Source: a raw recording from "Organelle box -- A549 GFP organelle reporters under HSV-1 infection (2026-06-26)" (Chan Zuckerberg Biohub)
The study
Live human lung adenocarcinoma cells (A549), each well carrying one GFP-tagged organelle marker, are left uninfected or given mCherry-tagged herpes simplex virus 1 (HSV-1) at MOI 3 and imaged on a spinning-disk confocal.

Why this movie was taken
It is one field of well B3 (infected), from a collection that films several organelle markers with and without virus; for this marker there are 32 infected fields (wells B3, C3) and 9 uninfected (A3). It was not chosen for what it shows. Top left: SLC3A2-GFP, a plasma membrane marker, as a maximum projection that may not span the cells' whole depth. Top right: label-free phase reconstructed from brightfield, one plane. Bottom left: viral mCherry, which fills infected cells, one plane. Bottom right: Hoechst (DNA), one plane. Seven frames, at 0, 3, 6, 9, 12, 15 and 18 h after virus was added; 0.352 µm per pixel. Fluorescence is shown with gamma 0.7 and fixed contrast; the brightest parts can saturate. Bleaching, drift and focus are uncorrected. Cells can move, divide or detach unseen between frames.

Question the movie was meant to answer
Do the plasma membrane marker, cell shape, nuclear DNA stain and viral mCherry signal change over 18 h after virus is added, and if so when and in which cells?

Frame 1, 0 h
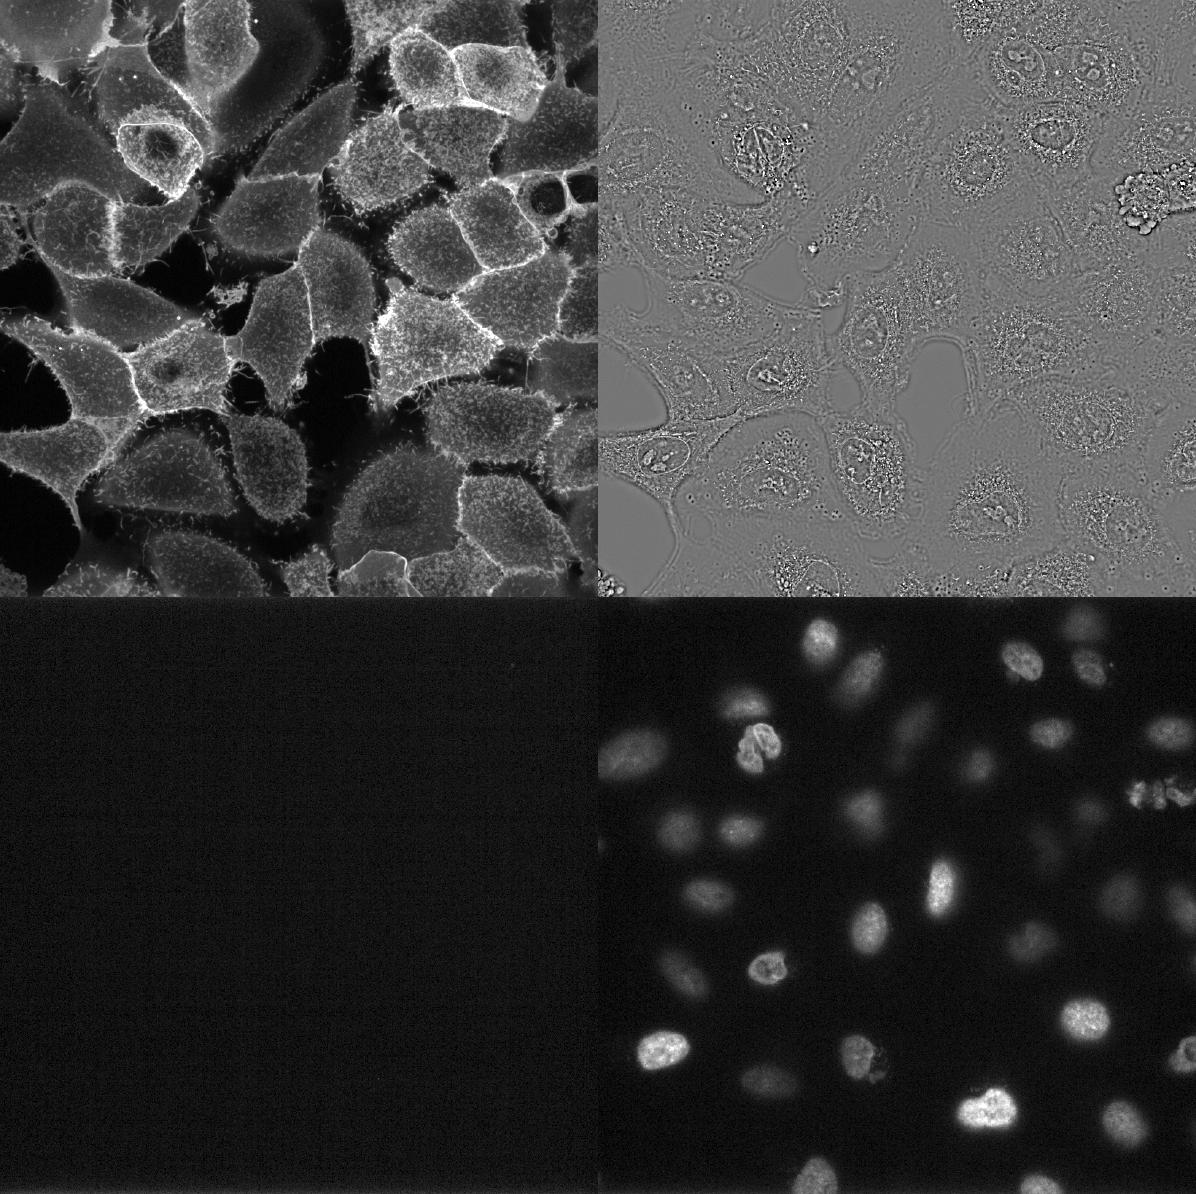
These A549 lung adenocarcinoma cells form a patchy epithelial sheet, and the experiment will ask how HSV-1 remodels their surface, shape and nuclei. SLC3A2 (CD98 heavy chain) is a single-pass glycoprotein that escorts amino acid transporters such as LAT1 to the plasma membrane and also binds integrins, so it links nutrient uptake to adhesion. In other work, HSV-1 fuses with the cell, sends its capsids to nuclear pores and replicates DNA in the nucleus, pushing host chromatin aside. Viral mCherry should report when viral gene expression becomes detectable in each cell.

At 0 h the cells look spread and attached. SLC3A2 outlines their contacts, where two membranes meet, and dots their surfaces and fine edge protrusions, probably microvilli and filopodia or retraction fibres. Its level varies between neighbours, probably through differences in expression and cell height. Phase shows flat cells with granular cytoplasm around the nucleus and clear nucleoli. No cell has detectable mCherry, as expected before viral protein accumulates.

Most nuclei are smooth ovals, some blurred by focus. However, one compact, SLC3A2-bright cell has a deeply lobed or paired nucleus, and a blebbing cell at the right edge of the field has a lumpy, broken-up Hoechst profile. That could be early apoptosis, or a stressed cell blebbing with an irregular nucleus. Both are too early to blame on viral replication, so they set the baseline.

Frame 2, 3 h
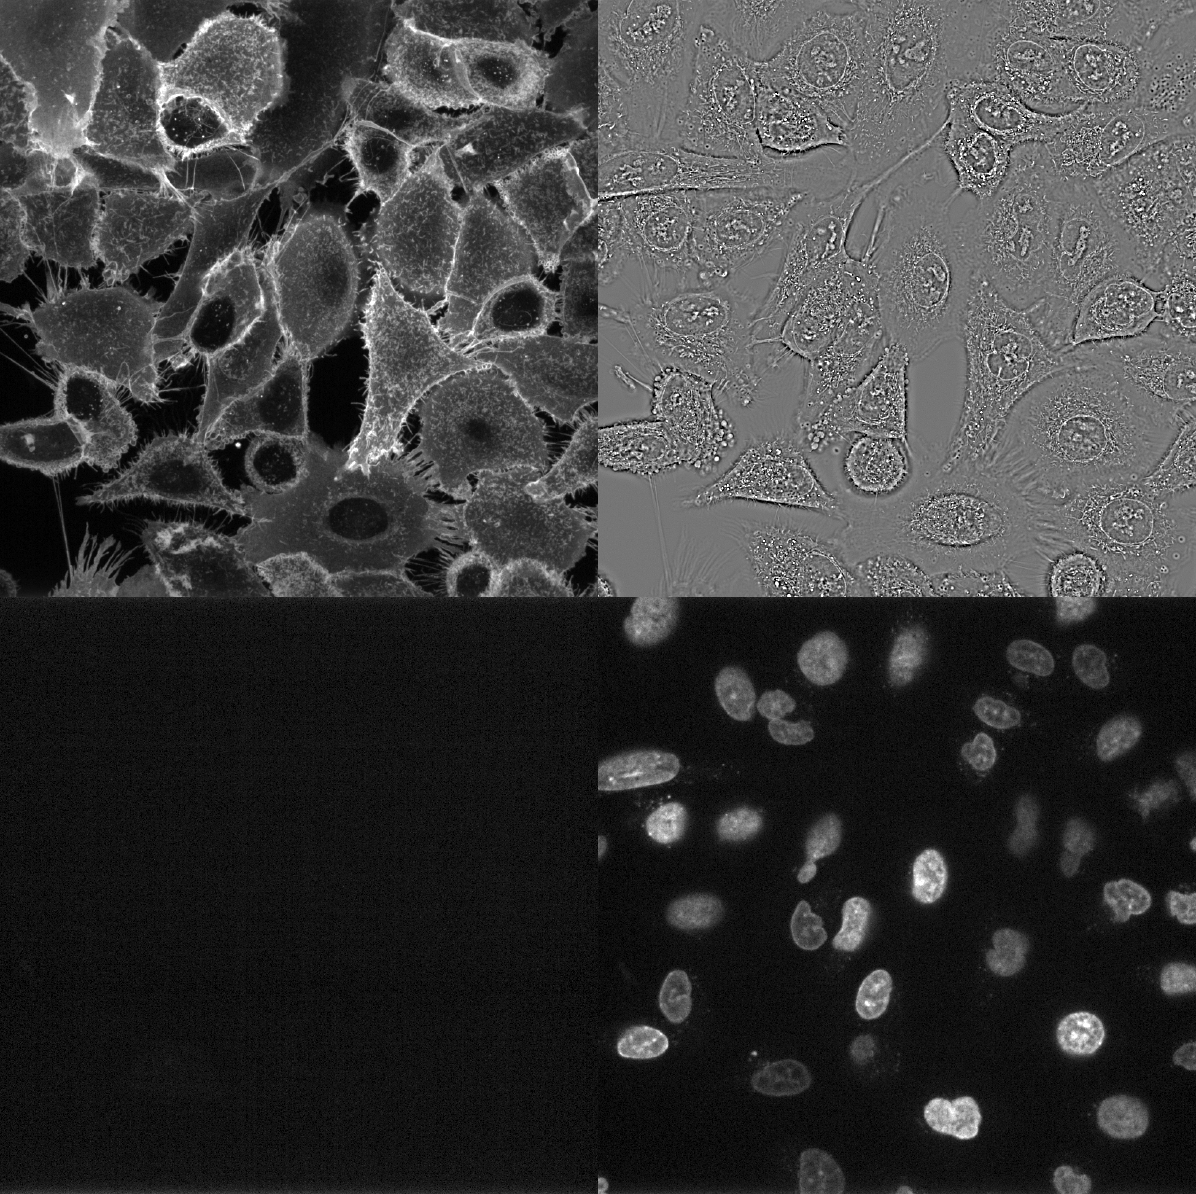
The sheet is loosening while viral expression is only just reaching the detection limit: one triangular cell at lower left shows very faint mCherry at 3 h, and no other cell has any. Many cells have shifted and narrowed their contacts. SLC3A2 now lines spiky margins and long thin strands spanning gaps, probably retraction fibres left where adhesions hold as the cell edge withdraws. At least one cell in the lower half has rounded, and others are now triangular or drawn-out. Actomyosin contraction and weaker adhesion could produce this. Uninfected fields at 3 h stay flat and are filling their gaps, so ordinary A549 migration is an unlikely cause; early infection or exposure to the virus preparation fits better.

Dark, nucleus-sized gaps in SLC3A2 mark nuclei, which exclude this membrane protein. They probably show because the projection now misses the upper membrane, so they are not evidence of lost SLC3A2. Sharper Hoechst also suggests a focus change. Several nuclei look indented, but chromatin is not clearly pushed to the rim. A spread cell with an irregular nucleus now occupies the blebbed cell's place, so that cell may have survived and flattened rather than detached.

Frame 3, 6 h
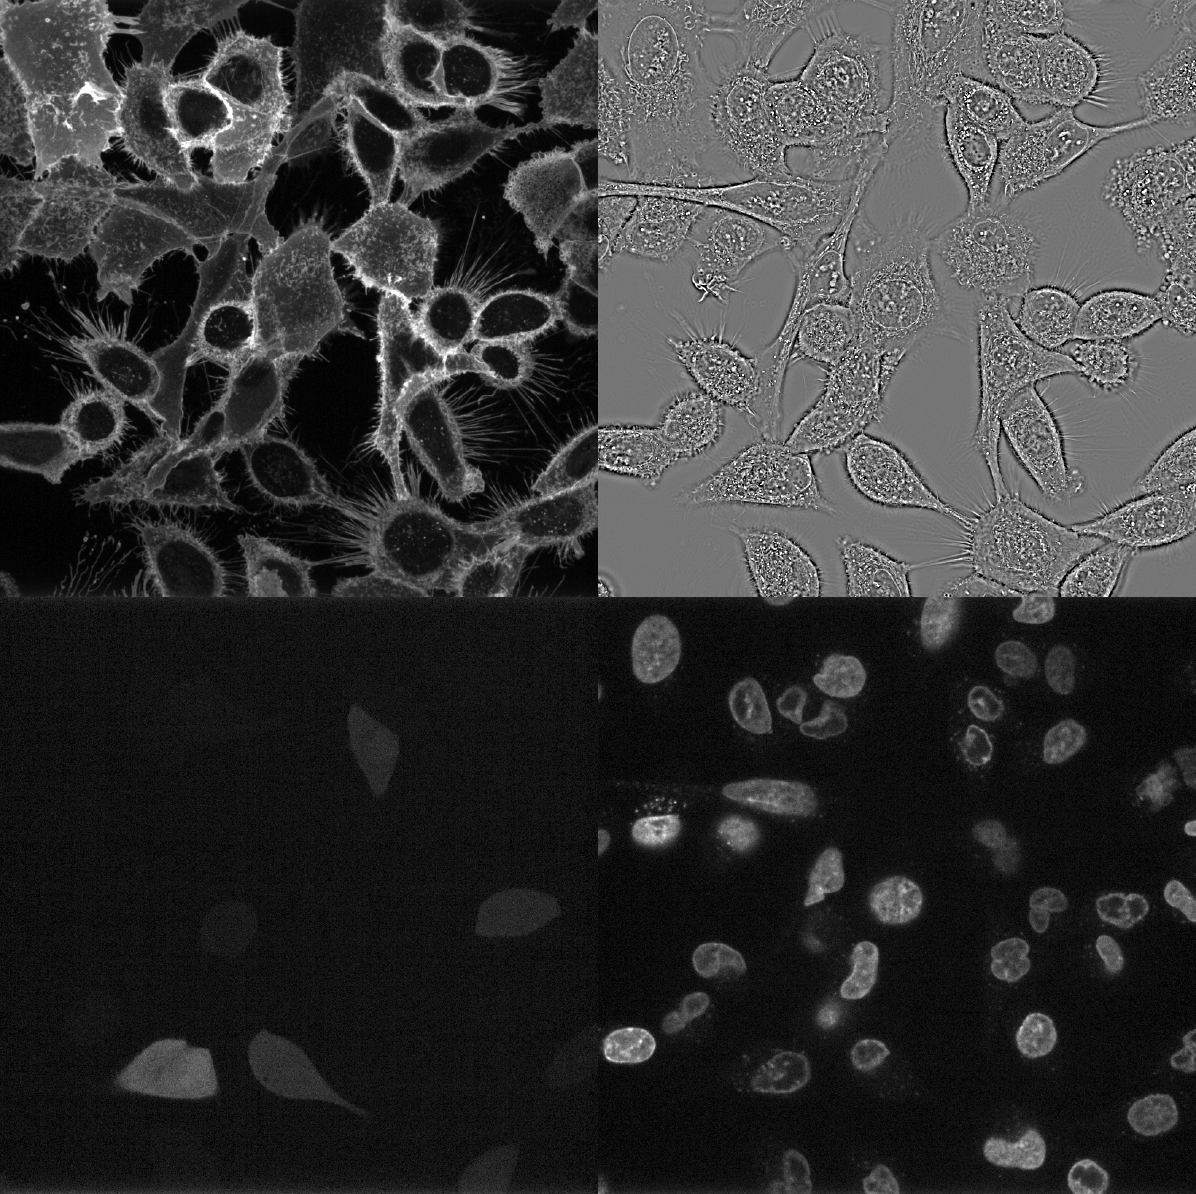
Viral gene expression has become plain, and host chromatin is being reorganised in the same cells. Five cells now clearly contain mCherry, brightest in the triangular cell at lower left, and about five others are faint. In the clear ones, Hoechst DNA forms a rim around a darker nuclear interior, probably because viral replication compartments are growing and pushing chromatin outward; in other work with infected Vero cells the two proceed together from about 4 h (PMC6832731). A pair of rimmed nuclei inside one SLC3A2 outline at upper left has only very faint mCherry, so chromatin can change while the reporter is barely detectable.

Retraction is much wider than mCherry. The large flat cell in the lower right has shrunk to a narrow body trailing SLC3A2-lined retraction fibres, without detectable mCherry, whereas the brightest cell has barely changed shape. Uninfected fields remain flat and nearly fill their gaps at this time, so infection still below detection, or contact with virus or infected neighbours, is a likelier cause than culture conditions alone. SLC3A2 remains at cell edges; dark centres now often exceed the nucleus, probably because the projection cuts through taller, contracted cells.

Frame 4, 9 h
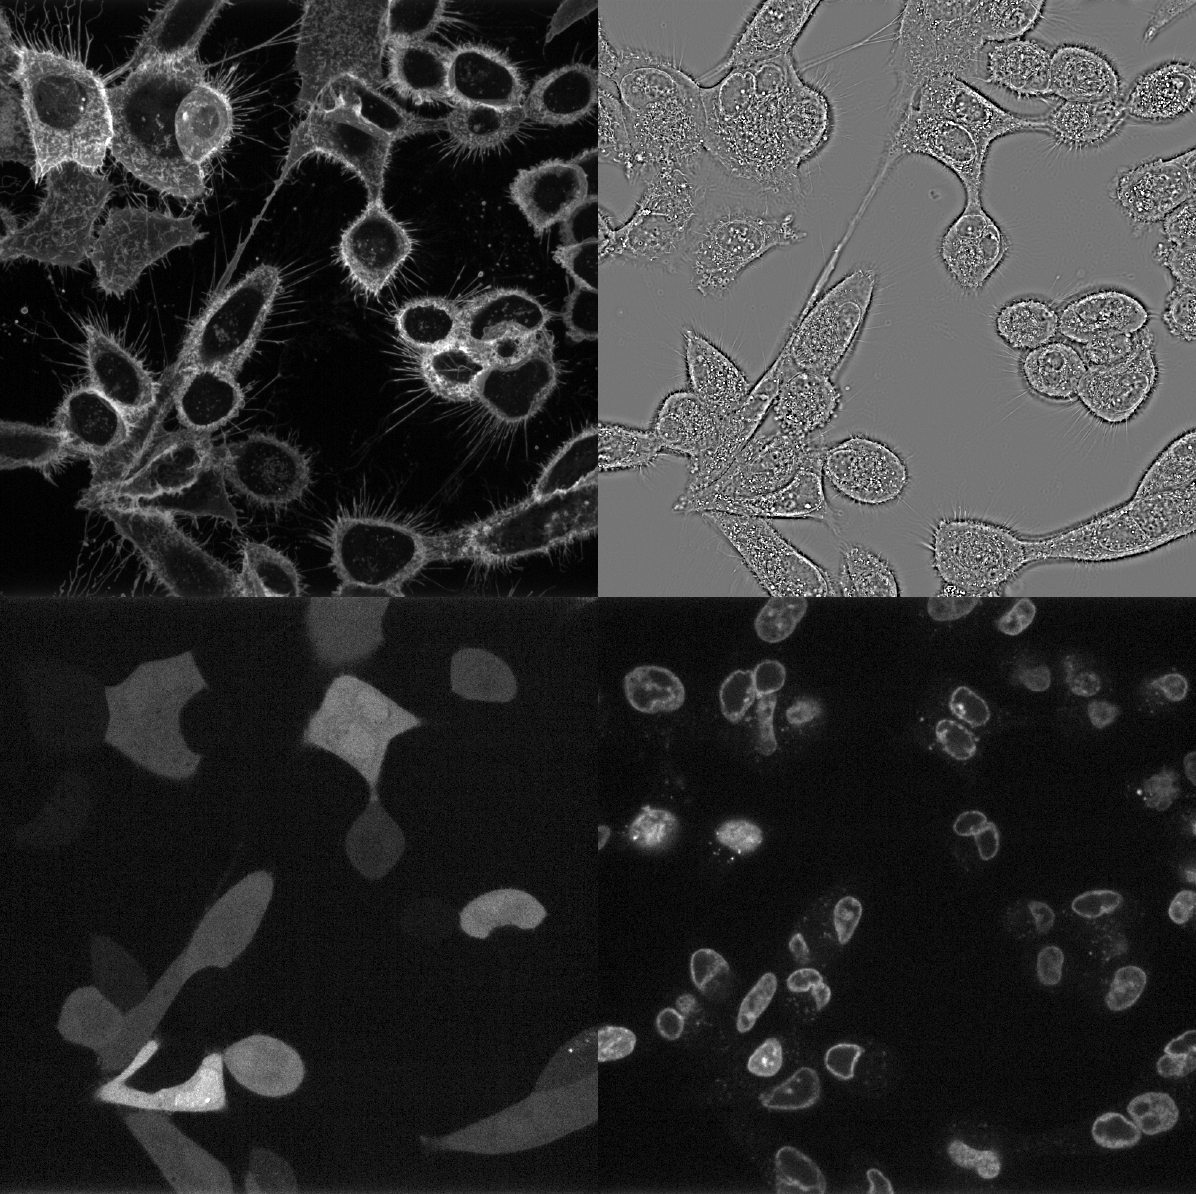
Viral expression has spread to well over a dozen cells, as a population infected at slightly different times would show, and nuclear remodelling has followed. Most mCherry-positive cells whose nuclei are in focus now have Hoechst DNA in a thin rim around a darker interior, consistent with expanding replication compartments. Two spread cells at upper left with little or no mCherry keep bright, textured nuclei without rims.

The sheet has broken into compact clusters as contraction continues: cells now cover only about half the field, against about nine-tenths at 0 h, whereas uninfected fields have almost closed. The mCherry-positive tailed cell beside the bright triangular cell has withdrawn its tail and rounded, so infected cells do change shape. Yet most cells in the right-hand cluster, and the contracted cell below it, still lack clear mCherry. Contraction therefore goes with infection of the well but does not wait for the reporter. SLC3A2 stays on cell margins and retraction fibres, with no clear general loss.

At upper left, one mCherry-filled outline seems to hold two or three nuclei without SLC3A2 borders between them. Two of these probably belong to the cell that already had a paired or lobed nucleus, but the third seems to come from a neighbour that SLC3A2 still outlined separately at 6 h. Virus-driven fusion is possible, but overlapping cells could look the same.

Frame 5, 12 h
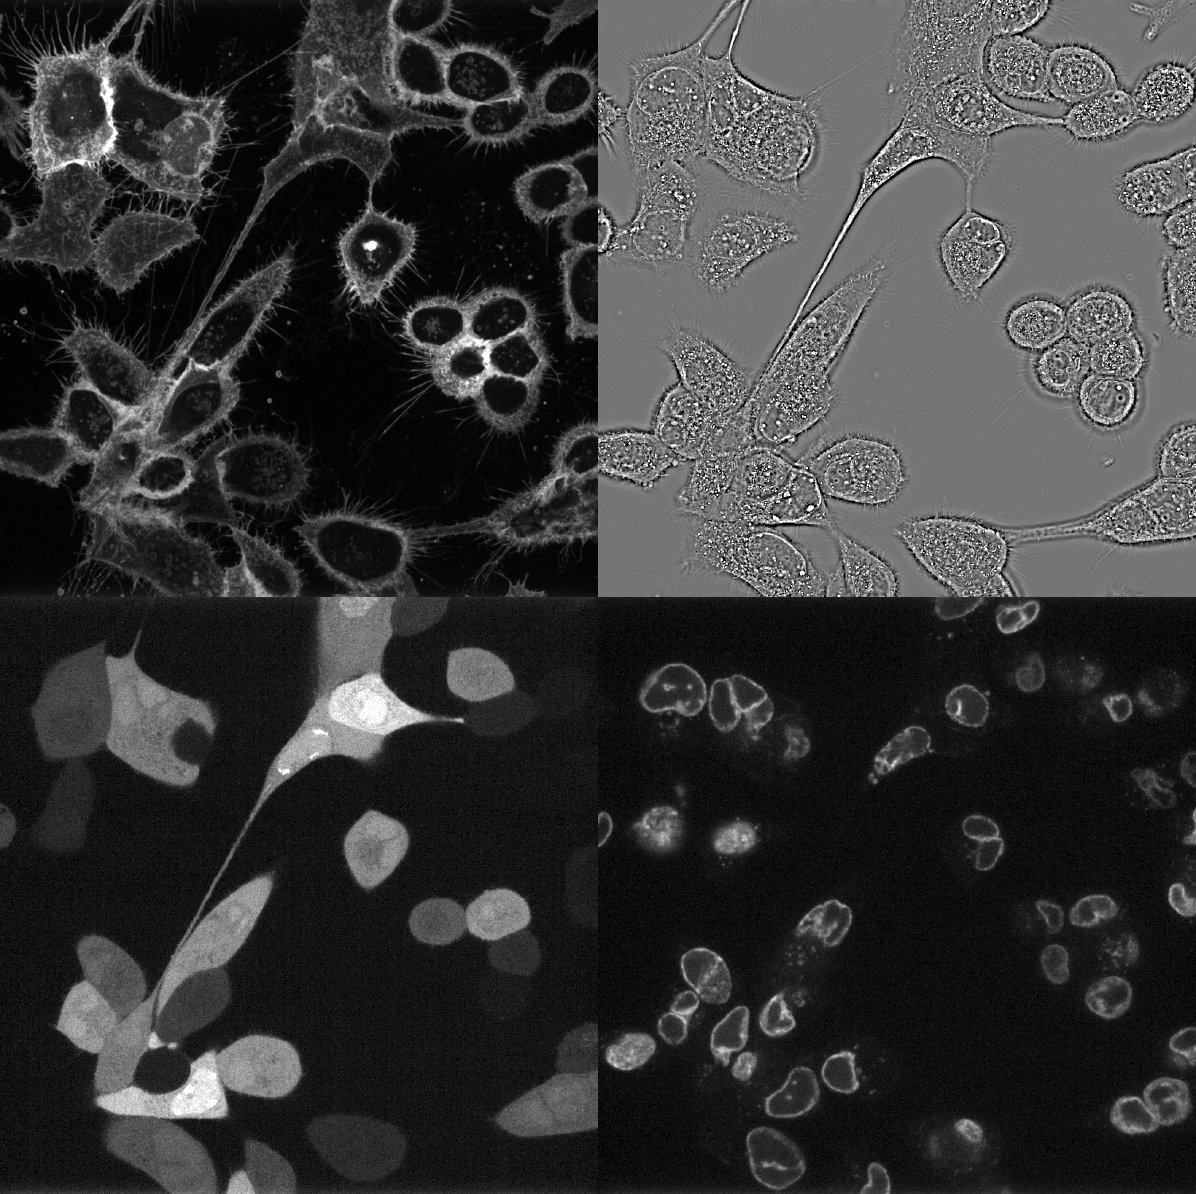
Viral expression has intensified and reached most of the field, including cells that contracted before they had detectable mCherry. The right-hand cluster, now more tightly rounded, contains two clearly positive and two faint cells, and the contracted cell below it has turned faintly positive. This strengthens the case that early infection drives contraction, but does not prove it. Conversely, an mCherry-negative cell at upper left stays flat with textured chromatin.

In the bright pair at upper centre, mCherry is now strongest inside the Hoechst-rimmed nuclei, probably because it accumulates in or around replication compartments. One of these cells stretches a thin mCherry-filled process about 100 µm long to the lower-left cluster, so retracting cells can stay tethered over long distances. The upper-left cell bordering the multinucleate outline has gained mCherry and a clear chromatin rim. Their different mCherry levels meet sharply at an SLC3A2-rich contact, so these two have not fused. The outline itself still shares one cytoplasmic mCherry level around its nuclei, keeping fusion possible.

SLC3A2 remains at cell margins overall, but the drop-shaped cell hanging by a thread from the bright pair has a new bright patch beside its two nuclei, perhaps trapped in Golgi or endosomes, or a membrane fold.

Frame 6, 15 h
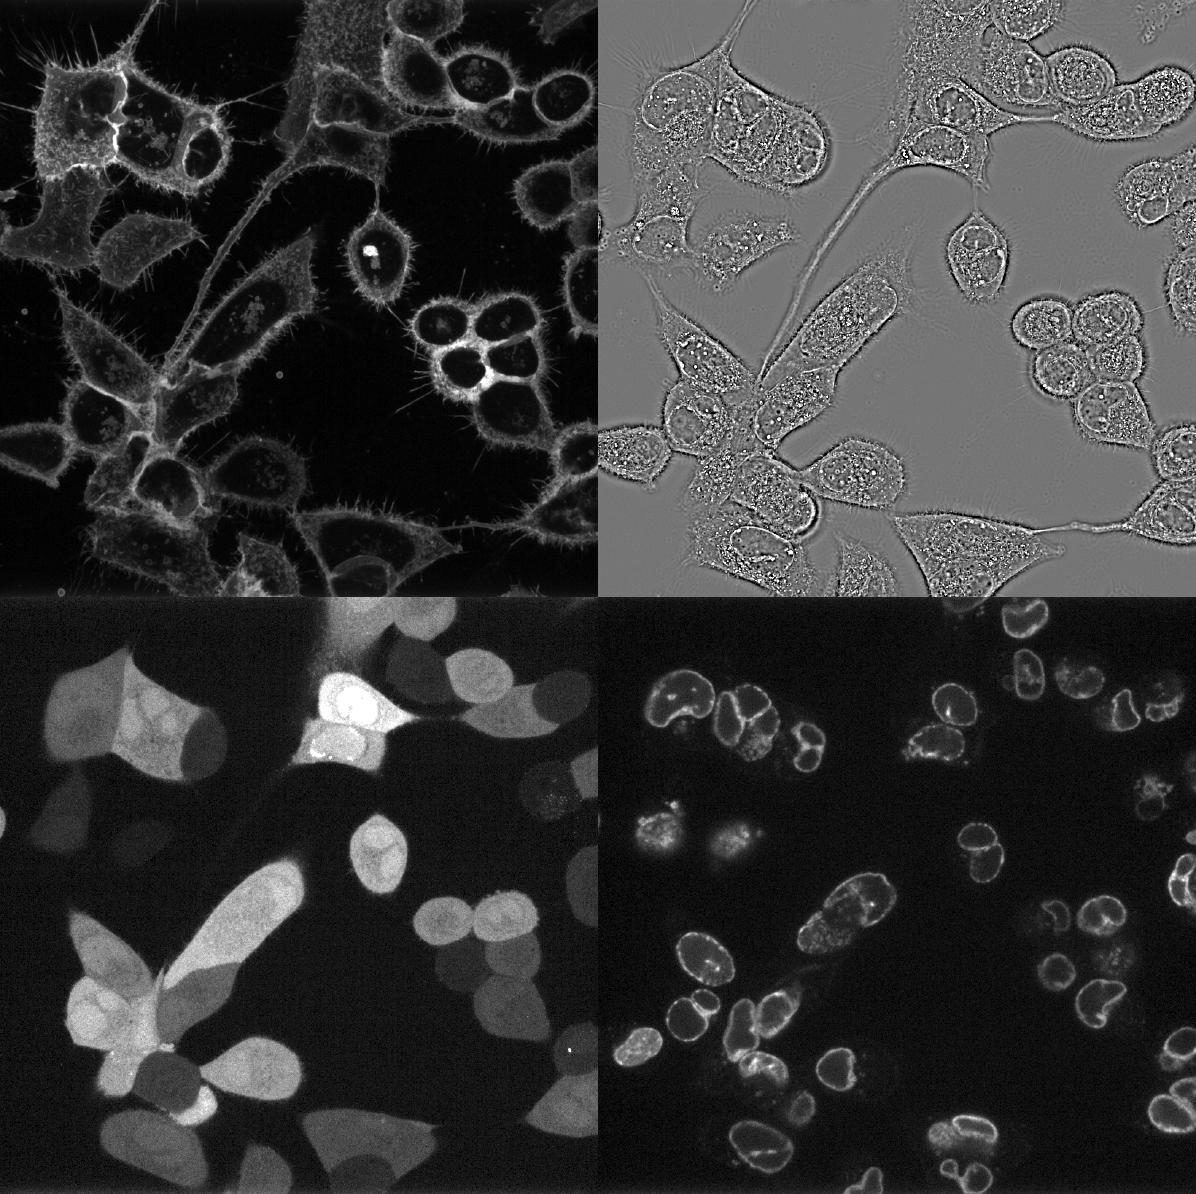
Infection is still catching up in the late cells, and nearly every cell in view now has some mCherry; one narrow cell at the left edge stays negative and keeps bright, textured chromatin. The flat upper-left cell and the dark cell inset in the multinucleate outline have turned faintly positive, and the right-hand cluster's lower cells have brightened. The flat cell keeps textured, though blurred, chromatin without a clear rim, as expected early in infection.

Contraction is not one-way: as its mCherry rises, the contracted cell below the cluster spreads back into a broad polygon, and the cluster's lowest cell also widens. Cells can therefore rebuild adhesions and protrusions during viral expression, so rounding is not a simple measure of infection stage.

mCherry now exceeds cytoplasmic levels in the drop-shaped cell's two nuclei and the multinucleate outline's three, suggesting nuclear accumulation. The inset cell keeps an SLC3A2 border and lower mCherry, so it has not fused. The brightest lower-left cell has dwindled to a sliver in this plane, through retraction, overlap or partial loss.

SLC3A2 still lines cell margins, and the drop-shaped cell's internal patch persists, but the margins are dimming, about a tenth below 9 h. Uninfected fields imaged the same way do not dim from 9 h, so bleaching is an unlikely cause. Less SLC3A2 synthesis, as host shutoff would cause, or removal from the surface could do this.

